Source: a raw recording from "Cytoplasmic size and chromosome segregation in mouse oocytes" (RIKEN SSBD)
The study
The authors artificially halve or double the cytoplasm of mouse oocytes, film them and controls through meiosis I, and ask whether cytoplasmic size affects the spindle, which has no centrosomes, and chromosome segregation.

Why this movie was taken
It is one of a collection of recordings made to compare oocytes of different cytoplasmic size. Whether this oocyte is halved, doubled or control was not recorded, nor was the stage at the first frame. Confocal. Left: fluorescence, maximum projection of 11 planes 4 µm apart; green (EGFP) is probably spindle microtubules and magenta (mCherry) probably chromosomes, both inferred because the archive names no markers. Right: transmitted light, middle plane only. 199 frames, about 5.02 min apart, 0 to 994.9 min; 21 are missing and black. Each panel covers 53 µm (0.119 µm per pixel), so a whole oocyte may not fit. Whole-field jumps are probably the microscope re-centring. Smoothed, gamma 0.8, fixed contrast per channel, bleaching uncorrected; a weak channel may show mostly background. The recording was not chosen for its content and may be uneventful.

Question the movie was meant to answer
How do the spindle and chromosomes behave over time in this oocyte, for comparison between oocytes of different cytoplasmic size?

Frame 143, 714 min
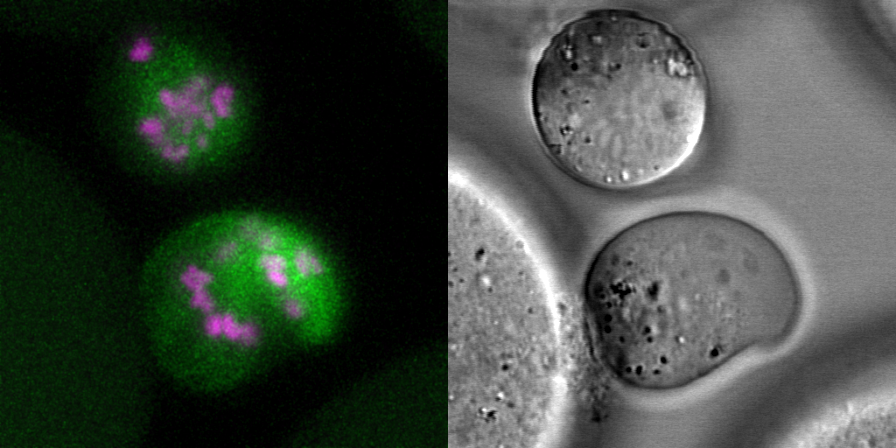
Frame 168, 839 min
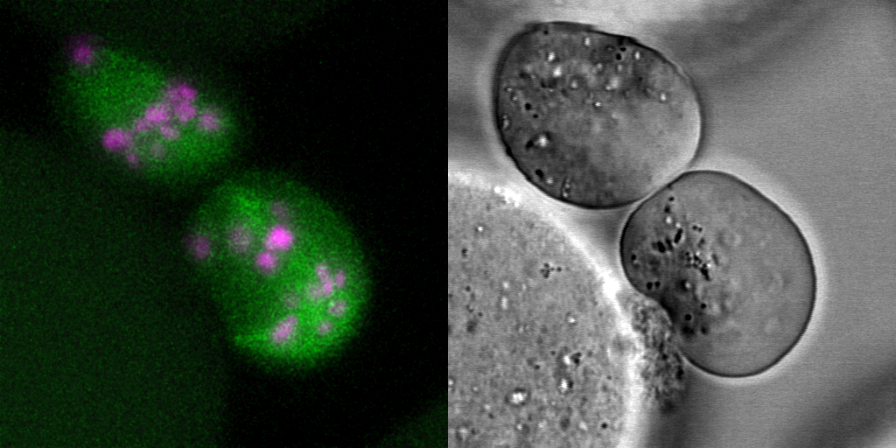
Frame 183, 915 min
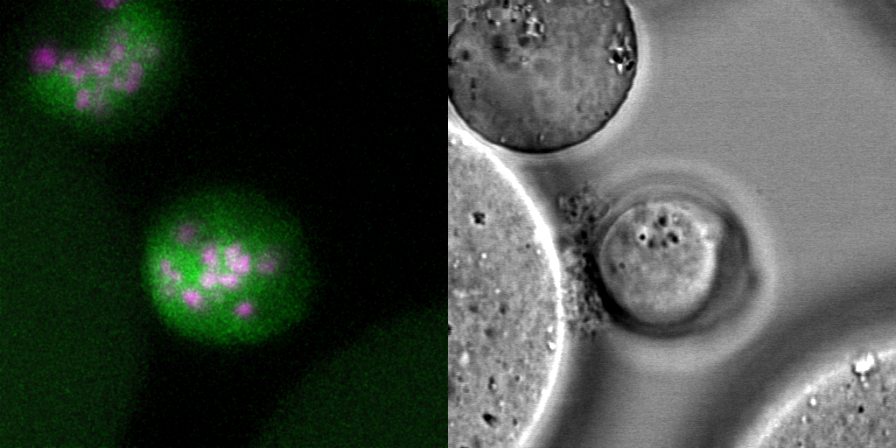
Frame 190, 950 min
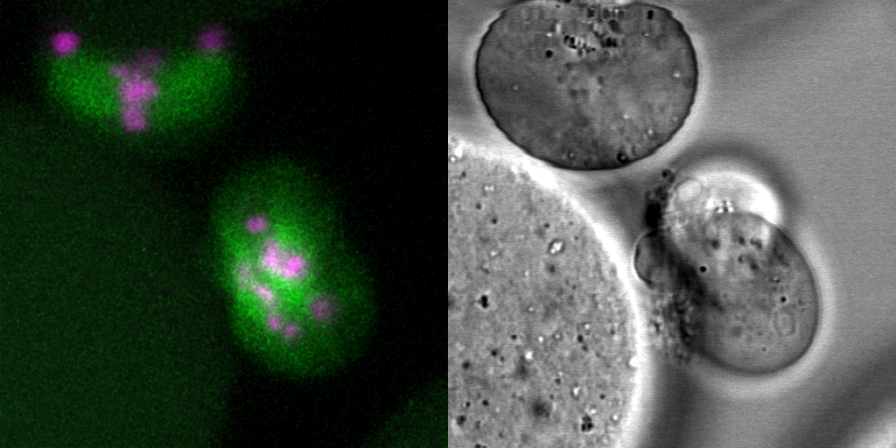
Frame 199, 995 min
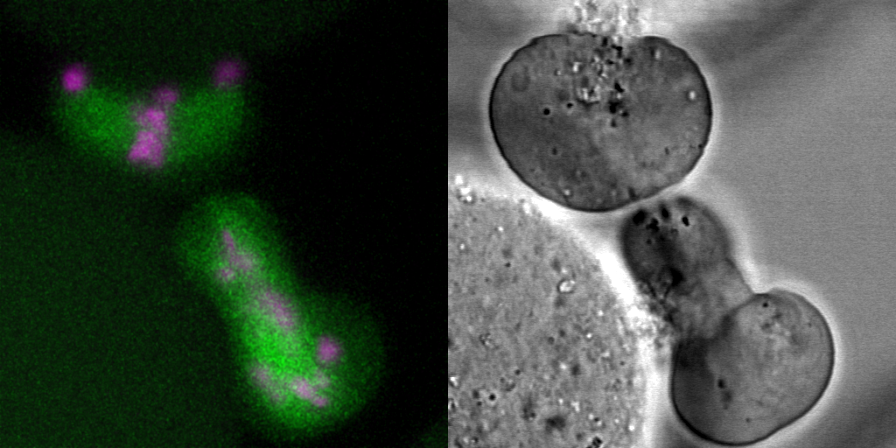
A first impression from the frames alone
A long-held plate with one stray chromosome at each end of the spindle. Frames show a strip of chromosomes flanked by microtubules on both sides, with one separate chromosome toward each end at 739-839 and 950-995 min. The two strays are about 17-20 µm apart in projection each time the spindle lies side-on, so the layout lasts for hours while the body rolls. No anaphase is seen. Established: a plate held without anaphase resembles metaphase II arrest, and stray polar chromosomes would normally be expected to congress. Inference: each stray may be an uncongressed dyad held near a pole. A less obvious reading is that one dyad lost cohesion early and its two chromatids went to opposite poles, which would give exactly one per end. A small cell may build a bipolar spindle and yet lack the pushing or capture needed to bring polar chromosomes in.

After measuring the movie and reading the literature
A polar body's plate with two stranded chromosomes
In one tiny cell, probably budded off by a mouse egg, most chromosomes line up in the middle of a two-ended spindle while one chromosome-sized spot sits near each end in all three side views spread over six hours.

What is missing comes first: there are no z-stacks, kinetochore or cohesin labels, no change of cell volume and no followed lineage. The cause and the identity of the two stray chromosomes are therefore untested, and everything rests on one body.

A third small body enters at frame 111 while the tracked oocyte's own spindle and polar body are both in view, so it is probably a neighbour's first polar body. Its chromosomes are scattered at 115-126. From 127 most form a plate between two half-spindles, with one spot near each end. This is seen in 3 of 3 side-on episodes (127-130, 148-169, 188-199), spanning 361 min, with no anaphase. The strays are 15-21 µm apart. The layout is not fixed: the angle between them falls from about 170° to about 108°.

The strays lie inside the cell in 6 of 6 frames checked. After correcting a faulty reference, their signal equals that of whole chromosomes in the same body (45 and 49 against 45; 59 and 62 against 53). Half-size sister chromatids are thus unlikely but not excluded, as no known chromatid was there to calibrate the test.

Are they the same two chromosomes throughout? Across 131-140 this cannot be seen. Stray A is followed from 141 to 199. Stray B overlaps the plate at 172-178, where a plate-edge chromosome looks as if it takes its place. A bounded rigid rotation of the same B fits better (0.55 against 1.34 µm), but reaches its size limit, so exchange stays possible.

Could projection produce it? A maximum projection can lay a chromosome from another depth over a pole, hides the strays end-on, and changes the angle. It is unlikely to put one spot at each end, inside the cell, in three orientations. Smoothing, contrast and the missing frames do not create the spots.

Why they stay out is open. The spindle is 18-21 µm long in a 22-27 µm cell. All 3 polar bodies followed in the four movies have misaligned chromosomes, but only 1 of 3 has this layout; 0 of 2 oocyte MII spindles have a far stray. Size, decline, light damage and marker load are confounded.

The source abstract does not mention this; the paper could not be read. Nearest opened work is misaligned chromosomes in extra-soft oocytes (PMC7125192) and persistent polar chromosomes in mitosis (PMC9101661). What remains new is one live example in a probable polar body. The original z-stacks would settle B's identity and chromosome size.

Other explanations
1. One dyad split early, one sister at each pole (about 8%). For: one spot per end. Against: both spots match whole chromosomes (45/49 vs 45; 59/62 vs 53); A looks two-lobed at 152-154. Not excluded: chromosomes vary in size, projection is focus-dependent, and no known single chromatid was available as a positive control.
2. Different chromosomes occupy the poles at different times (about 20%; compatible with the main explanation). For: smooth track of a plate-edge spot to the later left stray, and a spot remaining near +4 µm on the right; identity across 131-140 unseen. Against: rigid rotation of the same B fits better (0.55 vs 1.34 µm), but that fit hits its bound, and an exchanging chromosome need not move rigidly.
3. Strays outside the body or debris (about 3%). Against: inside the outline in 6 of 6 frames, turning with the body.
4. Partial or failed anaphase (about 5%). Against: layout follows scattered prometaphase directly and the plate persists.
5. General polar-body decline, phototoxicity or marker overexpression as main cause (about 45%). For: 3 of 3 polar bodies behave abnormally. Cannot be separated from small size here.

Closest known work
Nearest opened: PMC7125192 (passages), extra-soft mouse oocytes with one or several chromosomes away from the meiosis I plate (48% vs 15% of controls), entering anaphase on time. Same: strays beside an acentrosomal meiotic plate. Differs: oocyte meiosis I; here a probable polar body without anaphase.
PMC9101661 (opened, passages): review of mitotic polar chromosomes that stay near or behind poles, with segregation delayed by the checkpoint. Same: position and persistence. Differs: centrosomal mitosis.
PMC12457643 (opened, passages): misaligned chromosomes in Kif11-insufficient oocytes. Differs: genetic cause.
PMC4757572 and PMC3179692 (opened for keywords only, no match). PMC13258745 (not opened, search text only): inefficient spindle interaction of peripheral and polar chromosomes in human cells.
Left as new: only one live example of this layout in a probable first polar body; ten searches of open papers found no other, which is weak evidence of absence.

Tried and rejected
First photometry withdrawn: its reference contained peaks of another body and local backgrounds biased by neighbours; the corrected test removes the claim that strays are brighter than whole chromosomes. Unbounded rigid fit gave impossible lengths and was discarded for the bounded one. Chromosome counting end-on and from plate flux was unreliable in a maximum projection. 'Same layout while rolling' was narrowed because the projected angle falls from about 170° to 108°.

